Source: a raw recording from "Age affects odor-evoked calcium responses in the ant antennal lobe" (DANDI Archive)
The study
The authors image odour-evoked calcium in the antennal lobe of living clonal raider ants (Ooceraea biroi) and ask whether odour coding differs between young, nurse-like ants (about two weeks old) and older, forager-like ants (about two months old). Ants receive five general odorants, two alarm pheromones or paraffin oil solvent.

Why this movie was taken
It is one trial of many in that collection, not chosen for what it shows. An 18-day-old worker (clonal line B; ie1-DsRed, ObirOrco-QF2, 15xQUAS-GCaMP6s) is given 48% ethylpyrazine, a general odorant, triggered from 2.4 to 7.4 s. GCaMP6s reports calcium in Orco-positive olfactory sensory axons in the glomeruli. Right antennal lobe, two-photon; up is lateral, right is anterior, though the picture may be rotated or mirrored. Top row: mean of 4 planes 25-70 µm deep; bottom row: mean of 4 planes 85-130 µm deep. Left: fluorescence, contrast set separately per row. Right: dF/F against the first 3 volumes (dark grey no change, brighter a rise, black a fall). 40 volumes, 1.21 s apart, 0-47.18 s; 0.385 µm per pixel. Only 8 of 33 planes are used, so some glomeruli are missed. Planes are aligned in x and y only; depth shifts can cause flicker or bright and dark mottling, and bleaching slow dimming.

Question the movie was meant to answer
Does calcium in the glomeruli change around the ethylpyrazine stimulus in this young ant, and if so where, when and for how long?

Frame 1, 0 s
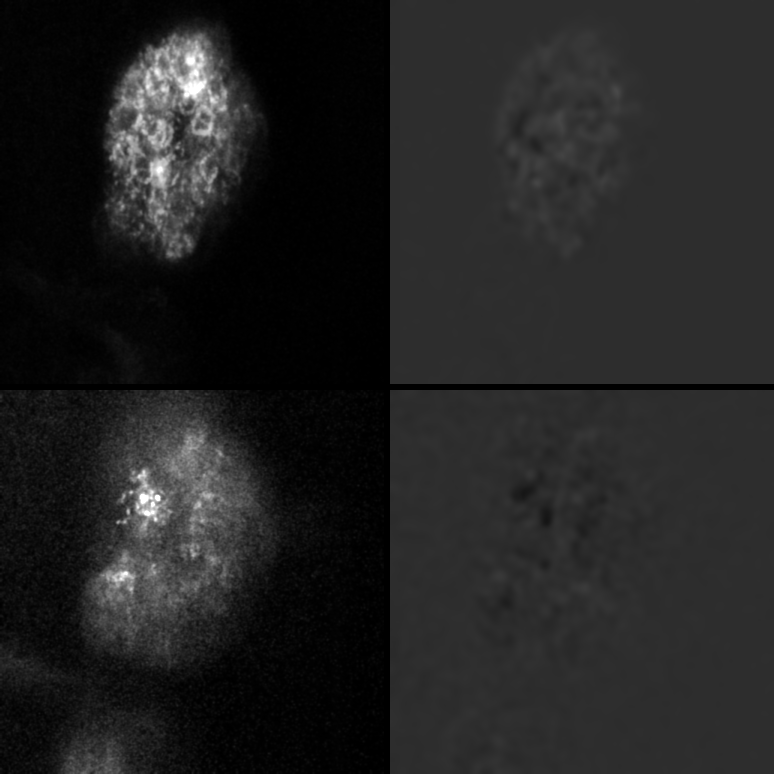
The ant's antennal lobe, its first odour-processing centre, is at rest before ethylpyrazine arrives. Sensory neurons in the antenna send axons here, and in insects generally those using the same odorant receptor converge on one or a few glomeruli, where they contact projection neurons and local interneurons. Clonal raider ants have roughly 500 glomeruli. When an odorant opens receptor-Orco cation channels, the neurons fire and calcium enters their terminals. GCaMP6s reports that presynaptic input, not the lobe's output, and its slow decay will outlast the spiking.

In the shallow planes, the labelled axons trace ring-like outlines packed side by side, as expected if terminals wrap the glomerular rims around less-labelled cores. Deeper, a compact cluster of bright puncta and a second patch stand out from a hazy lobe, blurred partly by light scatter. Their brightness could reflect dense axons, strong GCaMP expression or high resting calcium; one frame cannot separate these.

dF/F is nearly flat, with faint mottling and a few small dark spots in the deep lobe. As this volume belongs to the baseline, these are probably small fluctuations or depth shifts. The test is whether ethylpyrazine, triggered at 2.4 s, recruits a few glomeruli or many, and for how long.

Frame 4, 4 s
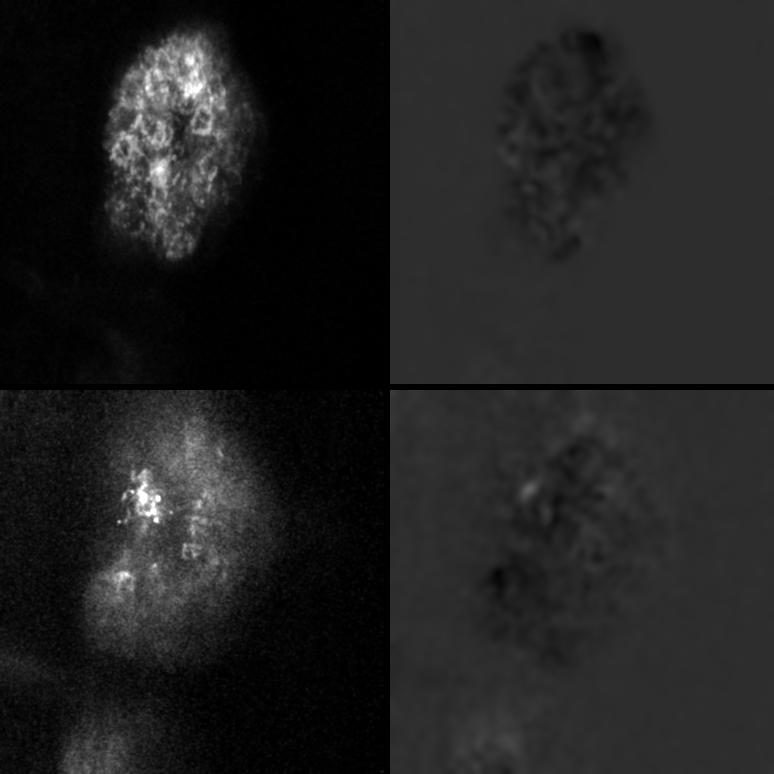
About 1.2 s after the ethylpyrazine trigger, the sensory axons show no calcium rise that clearly stands out from baseline. Across the shallow glomeruli the signal is slightly and patchily lower, but mottling at least as strong was present before the trigger. In the deep lobe, a small rise beside the bright puncta and a fall around the second patch are the most local changes. Neither can yet be called odour-evoked, because rises near those puncta were already visible around the trigger.

Tissue movement in depth is the likelier cause: a ring-shaped terminal field at the shallow lobe's edge sharpened before the trigger, and another appeared deeper by trigger time, as if different glomerular rims moved into the sampled planes. GABAergic interneurons can suppress sensory terminals in other insects, but suppression is hard to argue for here without evoked input first. Odour travel from valve to antenna, plus GCaMP6s's rise time, could still be delaying a response.

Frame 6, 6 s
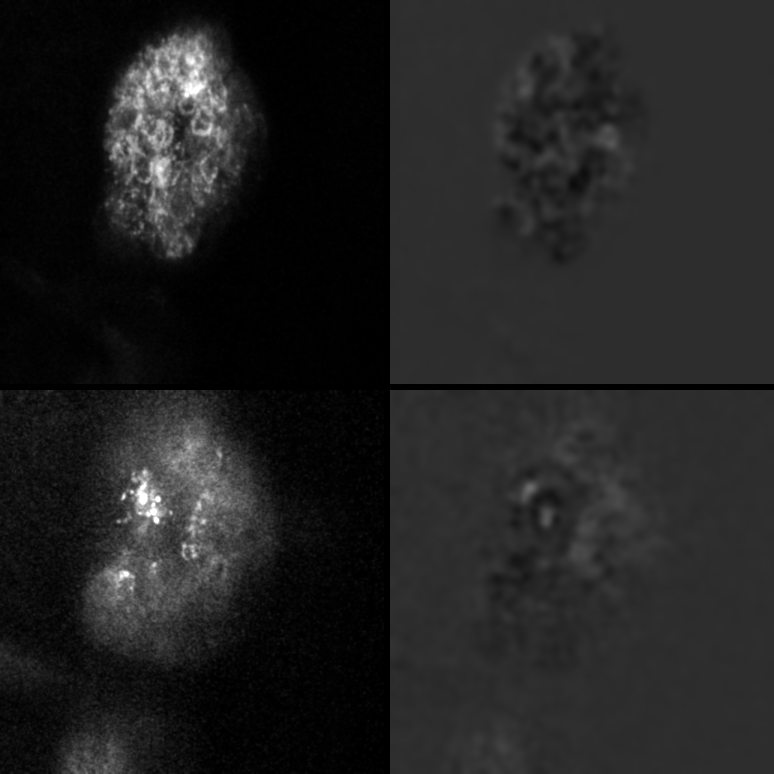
While ethylpyrazine is on, the first candidate calcium rises are appearing, but no deep glomerulus yet stands out. The sharpest change is shallow: a small spot at the lobe's edge, slightly below baseline at 5 s, is about 15% above it at 6 s. That is a step somewhat larger than its swings before the trigger, so receptor input to one glomerulus is possible. In the deep lobe a faint rise of about 8% also begins at the presumed lateral end, no bigger than fluctuations elsewhere at that depth. The 2-4 s lag would fit odour travel plus the time GCaMP6s needs to sum spikes.

The broad rise opposite the bright puncta, near the small ring-shaped terminal field, is weaker evidence: it was already about 5% up around the trigger and has only crept to about 10%. Movement remains a serious alternative there. Two spots in the puncta cluster brighten while their surround darkens, as expected if dense terminals shift or come into focus, and shallow glomerular rims have changed shape. A real response should strengthen or hold, then decay after odour offset at 7.4 s.

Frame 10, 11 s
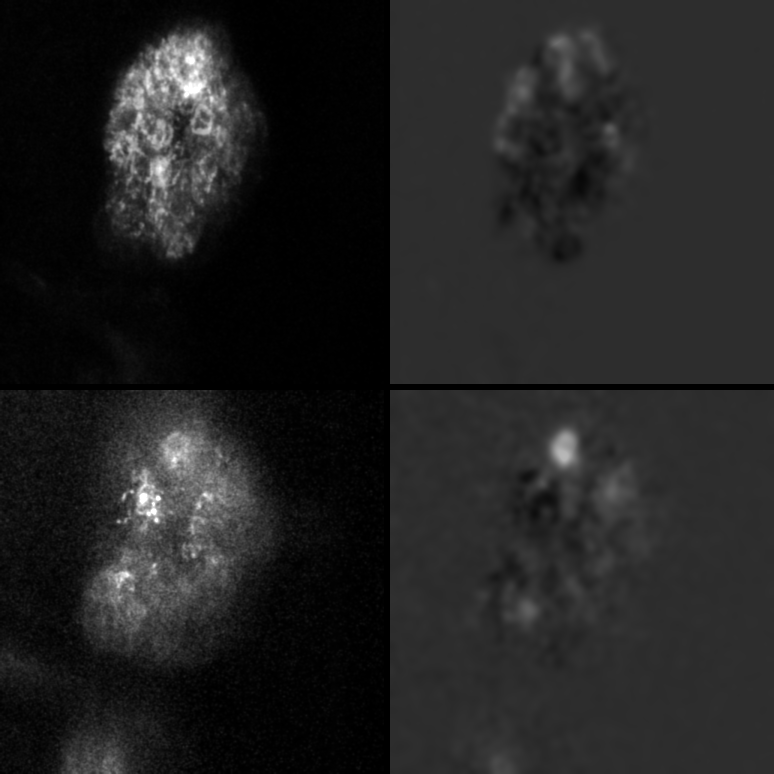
One glomerulus in the deep lobe, beyond the bright puncta at the lobe's presumed lateral end, now shows a convincing calcium rise. Its terminals stand about 12% above baseline at 7 s, 32% at 8 s and 60% at 11 s, in fluorescence as well as dF/F, within a compact patch of roughly 9 by 13 µm. This steady local growth fits axons sharing one receptor type being driven together. A weaker spot beside the second patch follows from 8 s to about 20%, and the broad rise opposite the puncta concentrates into a patch of similar size. Recruitment therefore looks like one strong input with a few weak ones.

Slow GCaMP6s decay cannot by itself explain a rise continuing 3-4 s after the valve closed; calcium entry probably continued, perhaps because odour arrived late or lingered. Movement still contributes: the deep ring-shaped terminal field fades by 8 s as the two puncta spots reverse, supporting a depth shift for those spots. Shallow areas at the lateral end and along both margins also rise by 10-15%, which could be weakly driven glomeruli or shifting rims.

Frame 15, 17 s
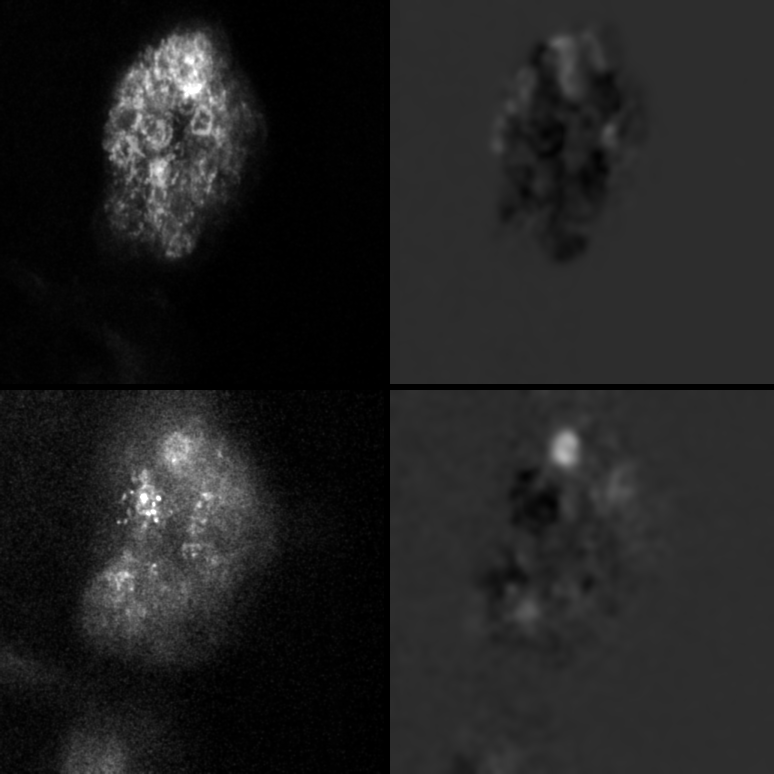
The strongly responding glomerulus is holding its calcium high rather than recovering: its terminals peak near 67% above baseline at 13 s and are still near 59% at 17 s, almost 10 s after the valve closed, without visibly spreading to neighbours. GCaMP6s usually decays over a few seconds or less, so a plateau this long suggests that calcium is still being supplied, by lingering odour, by receptor neurons that keep firing, or by release from stores inside the terminals. In fly receptor terminals, a 5 s odour evokes calcium lasting 40-90 s, with a delayed part that depends on stores (PMC3226658). The fixed, compact shape favours one input channel, but a lasting depth shift that left this glomerulus better in focus could also hold the signal up, so its eventual decay matters.

The two weaker deep patches persist to about 15 s and are a few percent lower by 17 s, no more than the lobe around them has dimmed, so their input need not be ending. Meanwhile, the signal falls around the puncta cluster and the second patch and across much of the shallow lobe. Bleaching and slow drift probably explain much of this; presynaptic inhibition is possible but cannot be separated here.

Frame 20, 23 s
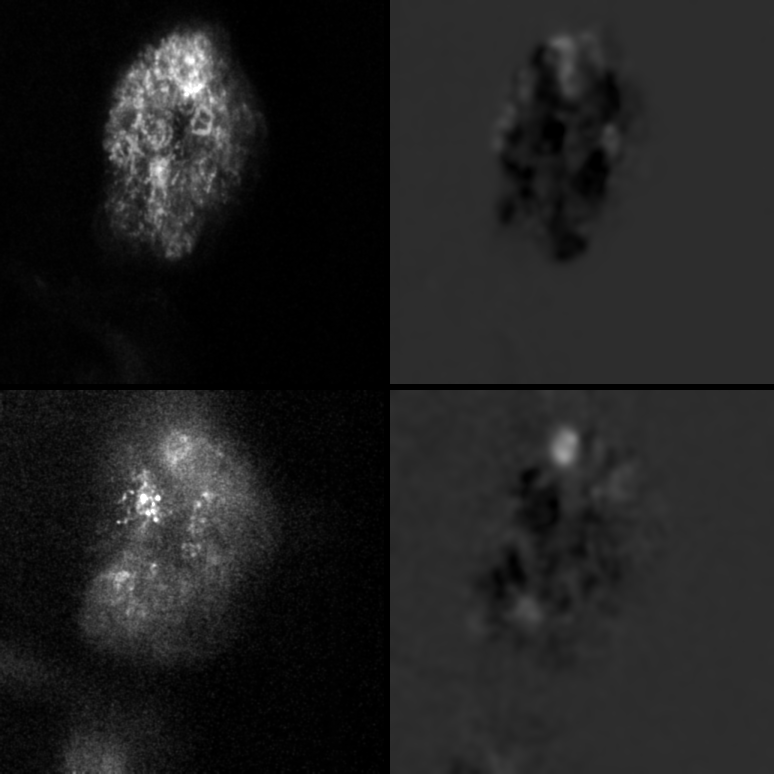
The main deep glomerulus has begun a very slow recovery. Its terminals dim from about 59% to 46% above baseline between 17 and 23 s, almost 16 s after the valve closed. That gradual decline is much slower than GCaMP6s usually decays, so lingering ethylpyrazine, continued receptor firing or slow release from terminal stores probably still supplies calcium. A held depth shift or bleaching could also shape this slope. The terminals stay brighter around the rim than in the core, in about the same proportion as at 11 s, so rim and core axons appear to be losing calcium together.

The weak patch beside the second patch falls by about the same fraction as the main responder, as expected if both follow one decaying stimulus; the broad patch opposite the puncta drops faster and is faint by 23 s. The shallow lobe has dimmed by about 10% on average but very unevenly: its centre is down by more than 20%, while the strip at the lateral end stays raised. Uniform bleaching cannot give that pattern, so slow drift or local calcium changes must add to it, even though most shallow rims hold their shape.

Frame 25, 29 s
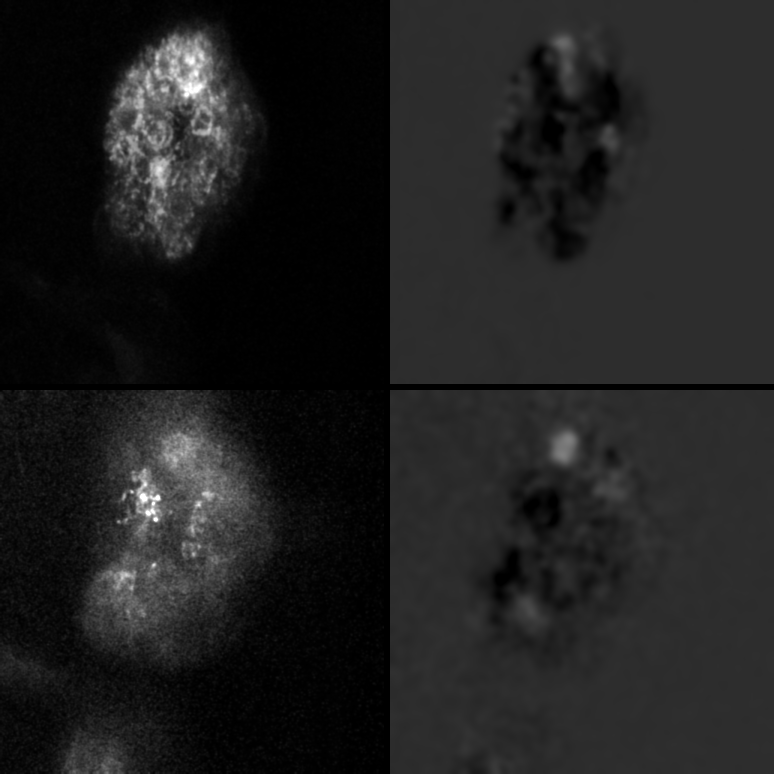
The main deep glomerulus keeps recovering slowly. Its terminals fall from about 46% to 37% above baseline between 23 and 29 s, about 22 s after the valve closed, with no spread to neighbours and no change in the balance of rim and core. The gradual decline with no abrupt drop fits a calcium supply that tapers, as lingering ethylpyrazine clears, receptor neurons slowly stop firing or terminal stores run down.

The broad patch opposite the puncta is briefly clearer at 25-27 s, returning to about 15%, then slips to about 10% by 29 s. A second odour-driven rise this late is unlikely; the deep lobe as a whole brightens by a few percent at the same time and a small shallow shift follows near 27 s, so movement is the likelier cause. The patch beside the second patch stays near 10%. Signal drops further in the second patch and, by 29 s, around the puncta, and stays low across much of the shallow lobe. Bleaching plus slow depth drift probably explain this; no new glomerulus is convincingly recruited.

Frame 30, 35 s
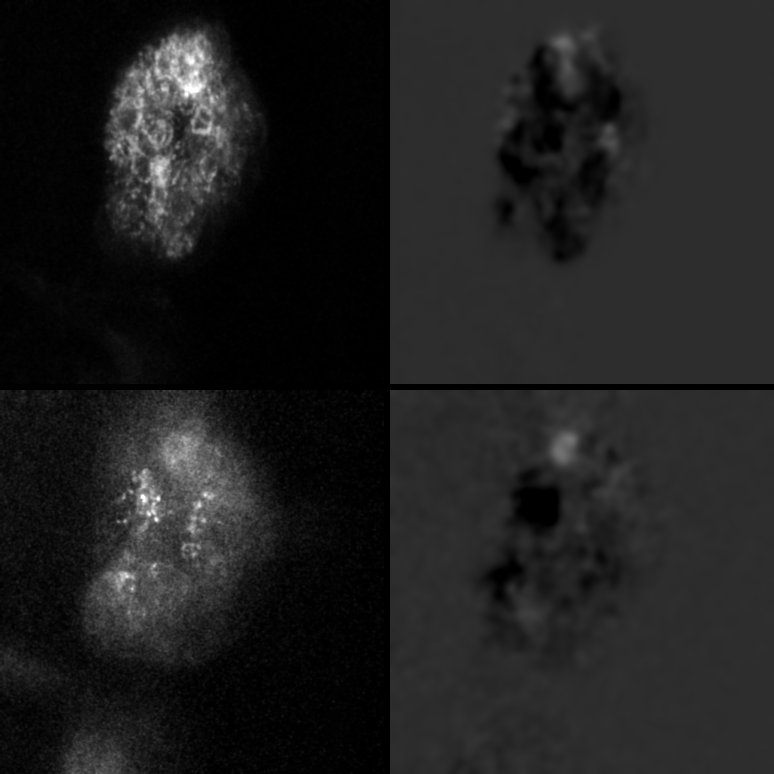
The main deep glomerulus continues its slow recovery, from about 37% to 30% above baseline by 35 s, 28 s after the valve closed. The nearby puncta cluster instead loses brightness abruptly: about 16% below its starting level at 29 s, it is nearly 30% below by 33 s and then levels off. So fast a local step, long after the odour pulse, is unlikely to be bleaching alone. The puncta dim and look smaller largely in place, keeping their arrangement, while the chain across the lobe is no crisper and the shallow glomeruli show no matching shift at that moment. That argues against a large movement of the whole lobe. A small local change of depth remains possible, since tiny puncta leave focus easily, as does a loss of resting calcium in these axons; nothing here identifies inhibition as the cause.

The main responder wavers by a few percent through the step without a comparable fall, so whatever dimmed the puncta did not act equally on both. The two weaker deep patches are near 5% by 35 s, with some flicker. The shallow lobe remains dim and patchy, while its raised strip near the responder's end persists; no new glomerulus is convincingly recruited.

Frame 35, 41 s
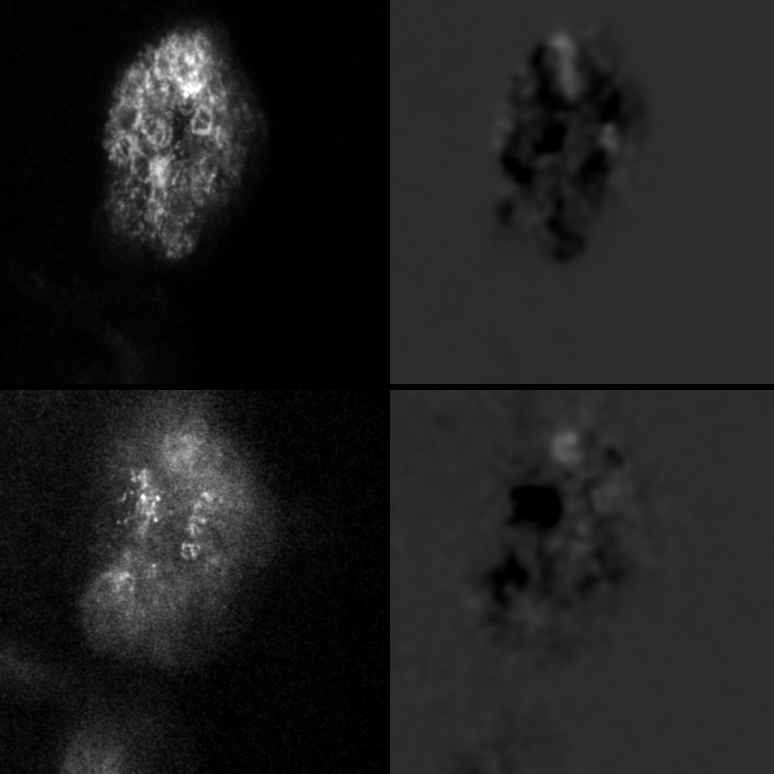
The main deep glomerulus is still recovering slowly. Its terminals fall from about 30% to 21% above baseline by 41 s, about 34 s after the valve closed, still without visible spread. The remaining rise looks patchy, but it is almost even from core to rim, so there is no good sign that one set of terminals keeps its calcium longer.

The lobe moves during this interval. At 39 s the second bright patch drops by about a tenth and loses several puncta, then largely recovers by 41 s, while a glomerular rim in the shallow lobe sharpens in the same volume. A brief, reversible loss that coincides with a change at the other depth is what a passing depth shift would give, and is weak evidence for inhibition. The puncta cluster dims a step further at 37-39 s, to nearly 40% below its starting level, and regains little by 41 s.

The weak patch beside the second patch is now close to baseline, and the broad one opposite the puncta remains only faintly raised. No new glomerulus is convincingly recruited.

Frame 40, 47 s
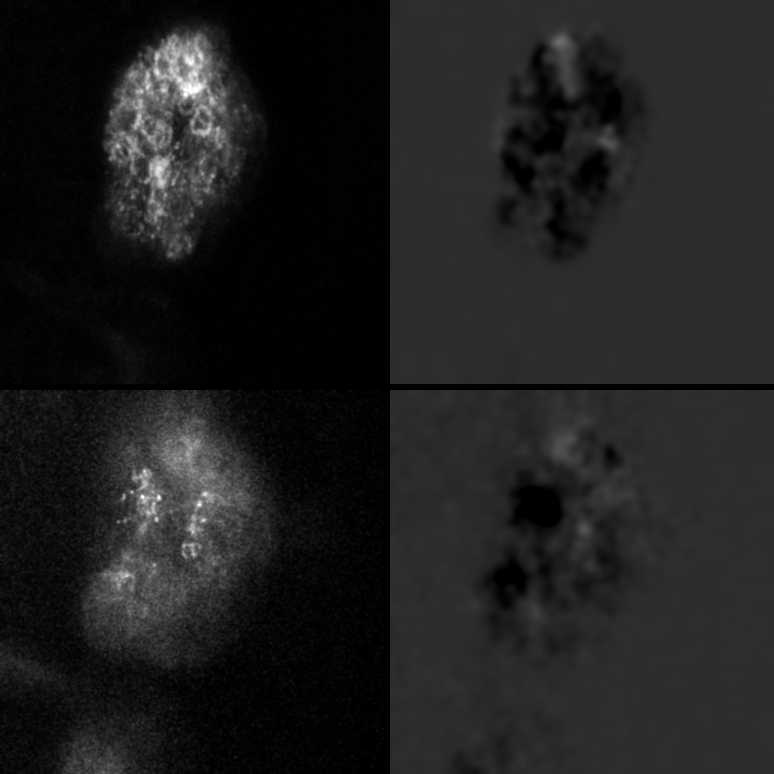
The main deep glomerulus nears the end of its slow recovery without quite reaching baseline. Its terminals are weakest, about 11% up, around 44-45 s, then look slightly broader and patchier at about 14% by 47 s, some 40 s after the valve closed. That late broadening is probably not renewed input or spread: over the same volumes the nearby chain of puncta resolves into a crisper line of beads with a small rise beside it, and the broad patch opposite the puncta returns faintly, all as expected if the tissue shifted in depth again. The puncta cluster and second patch stay low. The shallow lobe dips at 46 s and ends about 12% below its starting brightness, much as at 41 s.

Across the trial, the best-supported response is one strongly driven deep glomerulus, rising from 6-7 s, peaking near 13 s, halved by about 30 s and still slightly raised at the end. Its smooth fall, with a time constant of about 22 s, is better explained by a tapering calcium supply in the terminals than by the abrupt local shifts seen elsewhere. The weaker patches remain less certain, unsampled planes could hide others, and one young ant says nothing about age.

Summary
Olfactory sensory neurons carry odour information from the antenna to antennal-lobe glomeruli. In insects, axons sharing a receptor generally converge on one or a few glomeruli. Odorants open receptor-Orco channels, spikes follow, and calcium enters the terminals, so GCaMP6s here reports input to the lobe, not its output.

Before the 2.4 s trigger the lobe was at rest apart from mottling, and at 4 s no clear response had appeared. One compact deep glomerulus near the presumed lateral end then brightened from 6-7 s, reached 60% above baseline by 11 s, peaked near 67% at 13 s and declined smoothly, remaining about 14% up at 47 s. Lingering odour, continued receptor firing or calcium stores in the terminals probably sustained this. Two weaker deep patches rose to about 20% by 11-13 s and faded, and a shallow spot at the lobe's edge rose by 6 s. Much of the shallow lobe darkened unevenly, probably through bleaching and drift. The puncta cluster dimmed in steps from 30 s, cause unknown; a sharp loss in the second patch at 39 s mostly reversed by 41 s, as a depth shift would.

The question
Yes for one deep glomerulus. Its calcium was flat before the trigger, barely raised at 6 s, clear by 8 s, highest at 13 s, halved by about 30 s and not fully recovered at 47 s, so the rise lasted at least 40 s. Fluorescence and dF/F agree. In a second ethylpyrazine trial of this ant, a compact rise at the same place in the lobe began at the same time, reached a similar height and decayed with a similar time constant (18 s, against 22 s here). With ethanol that place showed no rise. So the response repeats in this ant and is not a general effect of the odour pulse, although no solvent trial was examined. The deep patch beside the second patch and the shallow edge spot also rose in the second trial and not with ethanol, so they are probably driven too; the broad patch rose again but is less certain, because that whole deep lobe brightened. The shallow strip is doubtful. Onset is known only to about one volume, and unsampled planes could hide other responders. Of two other young ants given ethylpyrazine, one showed a compact deep rise and one only mottling. Age cannot be addressed without older ants.

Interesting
1. The main glomerulus kept its calcium raised long after the valve closed. Ethylpyrazine may linger, its receptor neurons may fire persistently, or stores may release calcium in the terminals: in fly receptor terminals a 5 s odour evokes calcium lasting 40-90 s, with a delayed part that depends on stores (PMC3226658). I am confident of the slow decline, which repeats in the second trial, but unsure of its cause. Photoionisation recordings of the odour, antennal recordings and drugs acting on calcium stores would separate these.

2. A shallow strip overlying the responder rose from about 7 s, and its outer tip stayed about 20-25% up to 47 s while the deep glomerulus faded. It could be an upper part of the same glomerulus, a slower neighbour or a shifted edge. Confidence is low, because the tip also rose briefly by 10-15% with ethanol and had faded by the end of the second ethylpyrazine trial. Tracing the response through all 33 planes, with depth correction from a calcium-independent marker in these axons, would tell.

3. The deep puncta look unlike the shallow ring-shaped terminals, and they dim by 20-40% in all three trials of this ant, ethanol included, so their loss is not specific to ethylpyrazine. They could be large varicosities, axons in passage or autofluorescent deposits. The structural difference is clear, the identity a guess. GCaMP-negative siblings would test autofluorescence, and GFP with synaptic immunostaining or electron microscopy would show whether the puncta are synaptic.

